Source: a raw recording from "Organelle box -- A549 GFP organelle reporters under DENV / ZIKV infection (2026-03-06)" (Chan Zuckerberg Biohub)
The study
Live A549 human lung adenocarcinoma cells, each well carrying one GFP-tagged organelle marker (MAP4, TOMM70, VPS35, ATG101, ATP1B3 or PEX3), were imaged in 3D every 6 h on a spinning-disk confocal, in two uninfected wells, one Dengue-virus well and one Zika-virus well per marker.

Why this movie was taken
It is one field of many in a systematic survey of organelles under infection, not chosen for what it shows. This is Zika well D2 (9 fields with this marker; fields may overlap and are not independent replicates). Left panel: GFP-TOMM70, marking the mitochondrial outer membrane, as a maximum projection that may not span the whole cell depth; shown with gamma 0.7 and fixed contrast, and the brightest parts can saturate. Right panel: label-free phase, one plane, same field. 0.353 µm per pixel. Only 4 frames, at 0, 6, 12 and 18 h after the first; filming began a few hours after virus was added (exact delay and dose not given). No channel reports which cells are infected. Cells can move, divide or detach unseen between frames. No correction for bleaching, drift or focus. Uninfected (A2, B2) and Dengue (C2) fields are the comparison.

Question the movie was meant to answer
Do the distribution, shape or brightness of the TOMM70-labelled mitochondria, or the number and appearance of the cells, change over 18 h in a Zika-virus well, and if so how does this compare with uninfected wells?

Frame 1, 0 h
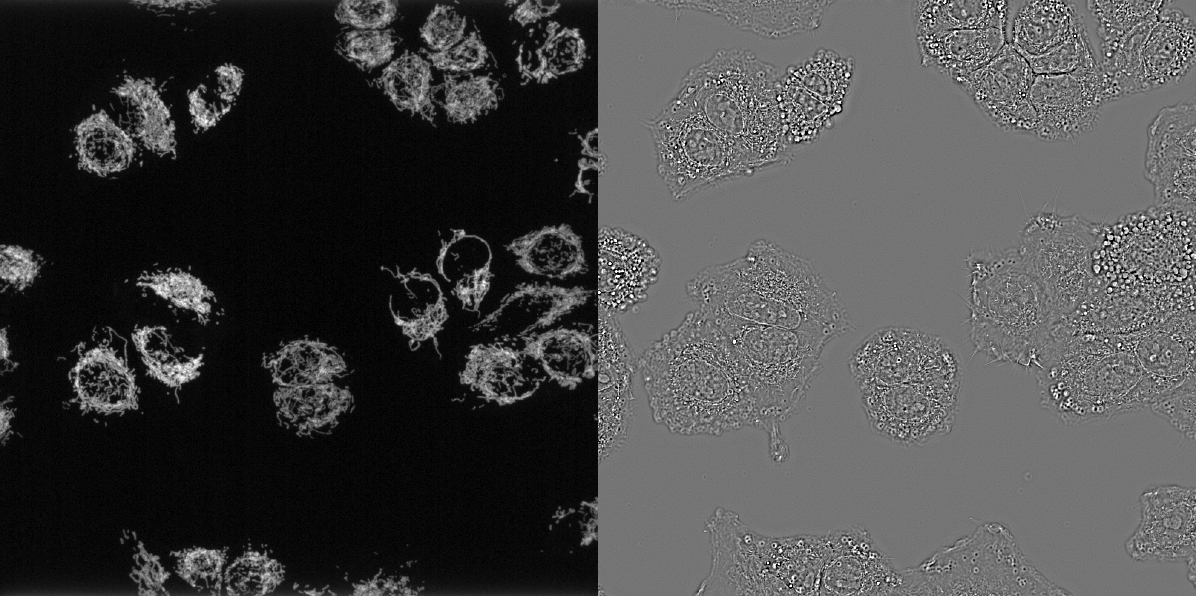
These A549 cells, a lung tumour line that grows in epithelial islands, carry GFP on TOMM70, an outer-membrane receptor that hands chaperone-bound precursor proteins to the mitochondrial import pore. In other work TOMM70 also relays antiviral signals from MAVS on the same membrane [PMC7583919]. The label therefore outlines an organelle that supplies energy, and also serves innate immunity and apoptosis. Mitochondria constantly fuse, divide and travel along microtubules. Zika virus replicates on remodelled ER that contacts them, and flavivirus studies report both elongation and fragmentation, depending on virus and cell type [PMC7785723]. The experiment asks whether either change, or cell loss, appears over 18 h.

At this early point most cells look viable: they lie flat, keep their contacts and show clear nuclei with nucleoli. Their mitochondria form dense tubular networks around the nucleus, with short pieces and a few long threads reaching outward, so fusion and transport are probably intact. The cells already differ, however. Some gather mitochondria into a crescent on one side of the nucleus, and two in the right-hand island have sparse, thin tubules curving around a rounded space, probably the nucleus. A few thicker cells are crowded with refractile beads that bulge along their margins, perhaps surface blebs, vacuoles or lipid droplets. None of this identifies infected cells: uninfected wells show the same crescents and beaded cells at this time.

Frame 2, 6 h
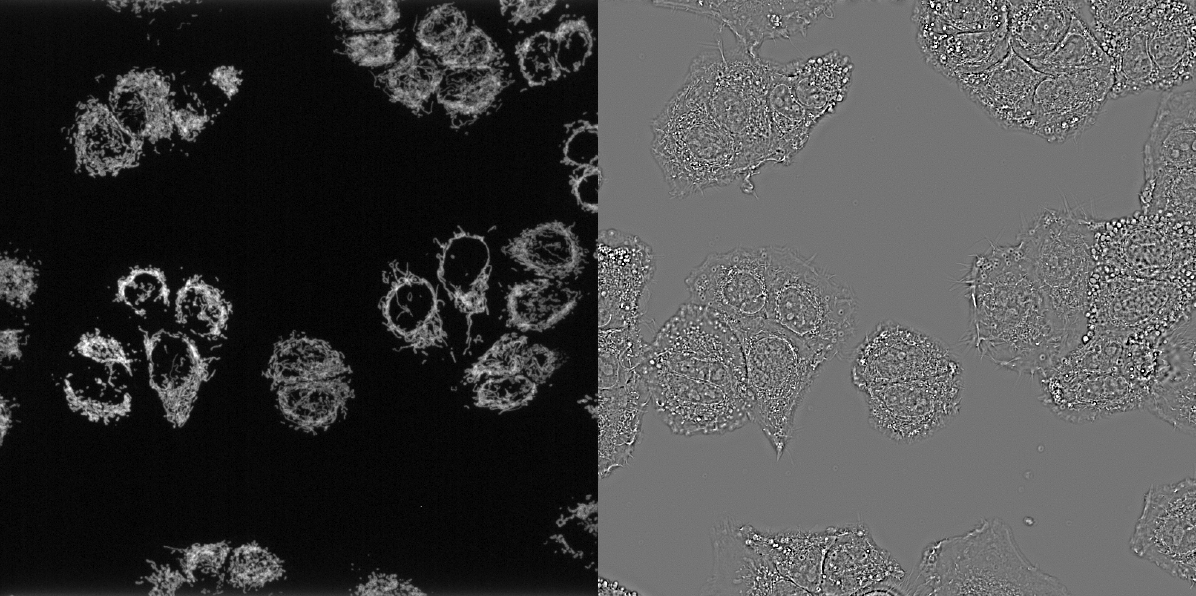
The cells are still proliferating, with no sign of widespread death. In the left-hand island, one large crescent of mitochondria has been replaced by two smaller neighbouring networks, each beside its own nucleus in phase. The upper cell therefore probably divided and shared out its mitochondria, though mitosis fell between frames and a neighbour could have moved in. The lower-left cell's ring has become two facing arcs, and phase now shows two nuclei pressed together between them where there was one. A second division is therefore likely, with each daughter keeping its mitochondria on the far side, although a single binucleate cell is not excluded. The island has gone from three nuclei to five.

The next cell has tapered, with its network wrapping the nucleus and filling the tail, as expected if mitochondria follow microtubules during a shape change. The two sparse networks in the right-hand island now close more fully around rounded spaces, supporting the nuclear interpretation. Tubules persist and the central pair barely changes, so neither general fragmentation nor collapse is evident. Divisions, tapered cells and one-sided networks also occur in uninfected fields over this interval, so nothing here points to Zika.

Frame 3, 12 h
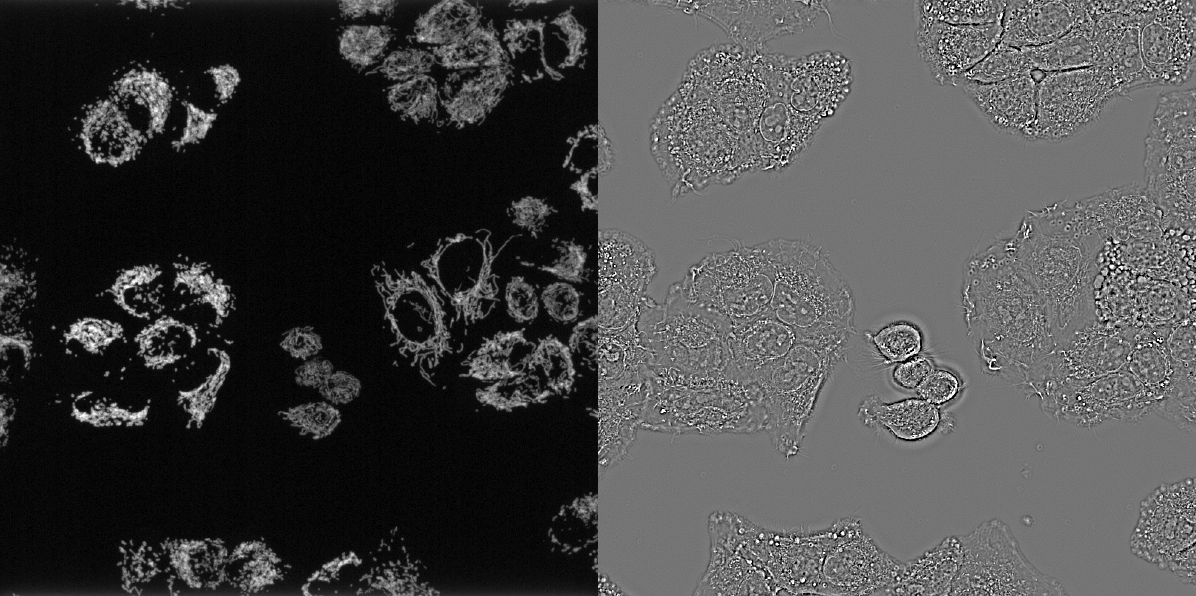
Mitochondrial shape is now diverging between cells. In the upper-left island and most of the left-hand one, networks that were largely tubular have become short rods and dots, some scattered away from the nucleus, so fission probably outpaces fusion there. A cell at the field's left edge has also spread into separate dots. The two sparse-network cells in the right-hand island instead hold longer, more extended threads, which argues against a field-wide focus artefact. Infection, stress or cell-cycle stage could each shift the balance, and uninfected cells can also hold short rods. One upper-left nucleus is now deeply notched, and one in the left-hand island is slightly indented.

The central pair has been replaced by four small, rounded cells with still thread-like networks. Both cells probably divided, since dying cells would more likely show collapsed mitochondria. Their summed TOMM70 signal is nearly 40% lower, probably because a maximum projection records less of mitochondria stacked in a tall, rounded cell. The tapered cell's network is now a separate ring and a tail, each beside its own nucleus, so it probably divided too. The two facing arcs have simply moved further apart. In the right-hand island, two small round networks lie where one larger beaded cell was, probably new daughters, and they remain crowded with refractile beads.

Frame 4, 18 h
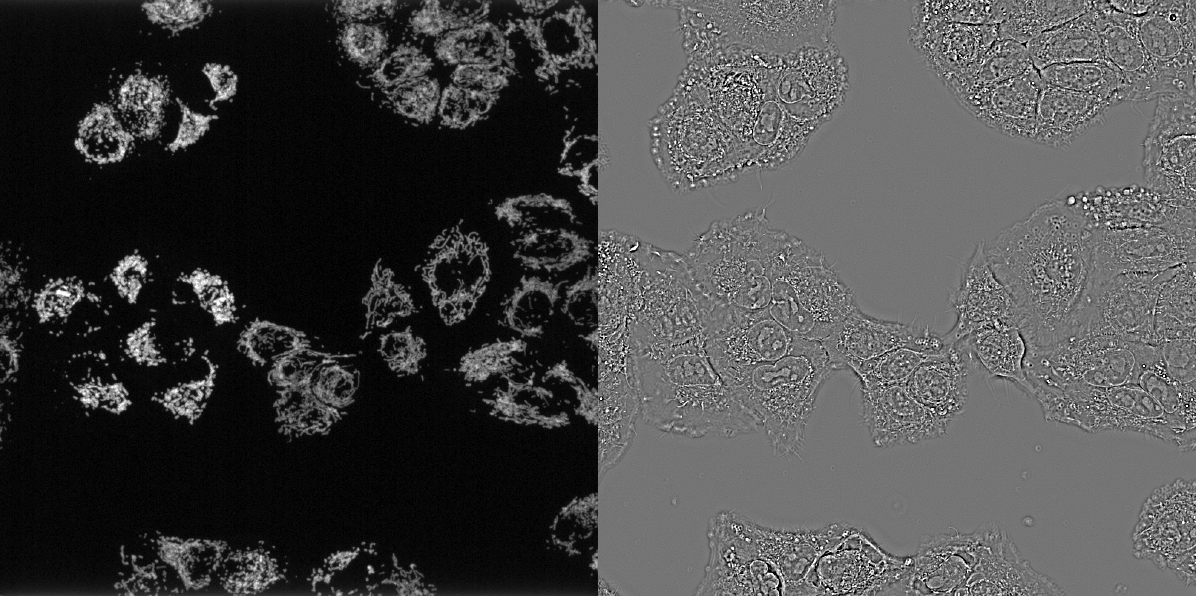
The split between cells has widened. In the left-hand island, mitochondria have fragmented further into short rods and thick dots, and networks that had curved around nuclei have drawn into compact clumps on one side, leaving scattered pieces beyond. The central ring has become such a clump, and the tail-shaped network has lost its long threads. Fission probably exceeds fusion, with retraction along microtubules or displacement by another structure. Uninfected cells at this time also gather mitochondria beside the nucleus, but these clumps mostly keep short tubules, so the dots are more unusual than the one-sided position. Another Zika field has many similarly dotted cells.

Several nuclei here look curved or indented in phase, and the upper-left notch persists. In other work, by 24 h, Zika gathers most ER into one compartment beside the nucleus and bends the nucleus into a bean shape [PMC8699624]. Infection is plausible but unproven, because some indentations face the mitochondrial clump, others face away, and shallow bean-shaped nuclei occur in uninfected wells.

The four rounded cells have flattened, joined their neighbours and extended long tubules, with their summed TOMM70 signal restored, supporting division over death. Their sharp threads beside the fragmented cells rule out poor focus. One sparse-network cell appears replaced by two small ones, probably another division. In the right-hand island the two beaded daughters have flattened and lost their beads, so that state was reversible. No widespread cell loss is visible.

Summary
A549 mitochondria balance fusion, fission and transport along microtubules, and each daughter cell inherits part of the network. At 0 h most cells held tubular networks around the nucleus. In phase the left-hand island went from three nuclei at 0 h to five at 6 h and about six at 12 h, with matching mitochondrial networks, so its cells probably divided. The central pair became four rounded cells by 12 h; by 18 h these had flattened and rebuilt long tubules, as expected after division.

From 12 h the cells diverged. In the left-hand and upper-left islands, tubules gave way to rods and dots, probably because fission outpaced fusion. By 18 h the left-hand networks had also drawn into compact clumps beside curved or indented nuclei, with scattered pieces beyond; one upper-left nucleus was already notched at 12 h. Cells in the centre, upper right and right-hand island kept threads. Zika's perinuclear ER compartment could displace mitochondria and indent nuclei [PMC8699624], but stress could also produce fragmentation, and no channel identifies infection.

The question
The movie answers this partly. Mitochondrial shape and distribution change in some cells: tubular at 0–6 h, fragmented from 12 h, clumped at 18 h in the left-hand island. Compared with three uninfected fields, one-sided clumping is not distinctive, because many uninfected cells show it, some from the first frame. The breakdown into separate dots is more distinctive: a second Zika field shows it in many cells, while uninfected clumps mostly keep short tubules and one Dengue field looks closer to uninfected. This contrast is judged by eye; field-wide measures of mitochondrial length and roundness overlap between conditions.

TOMM70 brightness shows no clear change. The clumps look bright, yet the upper-left island's summed signal stays within about 3% while its network fragments, so brightness there probably reflects packing. The left-hand island's sum rises about 25% by 12 h and ends about 13% above the start. Projection limits both readings.

Cell number rises without widespread loss, and the rounding at 12 h was reversible. The TOMM70-labelled area grew about 18% here and in the second Zika field, 37% in the Dengue field and 50–58% in the uninfected fields. That may mean slower growth, but it comes from few fields with different starting densities and cells crossing the edges. Whether Zika causes any of this remains unproven.

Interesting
1. Fragmentation is shared within islands. Related cells might share susceptibility, or infection might spread locally. The pattern is fairly clear, its cause unknown. Viral envelope or NS3 staining after lineage tracking, across all fields, could separate these.

2. The left-hand cells probably divided before their mitochondria clumped, whereas the four upper-left cells fragmented without a visible division. Incomplete recovery after mitosis is therefore an unlikely general cause, and the four central cells rebuilt tubules within 6 h. Early infection may permit division, or daughters may have been infected later. I am moderately confident of the order. Imaging every 10–15 minutes with a Zika reporter and a nuclear marker would test it.

3. Curved nuclei accompany one-sided mitochondrial clumps at 18 h. An expanding ER compartment could push on both, but the indentations do not consistently face the clumps, and uninfected cells combine shallow bean-shaped nuclei with one-sided mitochondria. Confidence is low. ER and double-stranded RNA labelling with 3D nuclear imaging, plus a replication inhibitor, would test whether deep indentation follows viral replication; microtubule labelling would test retraction instead.

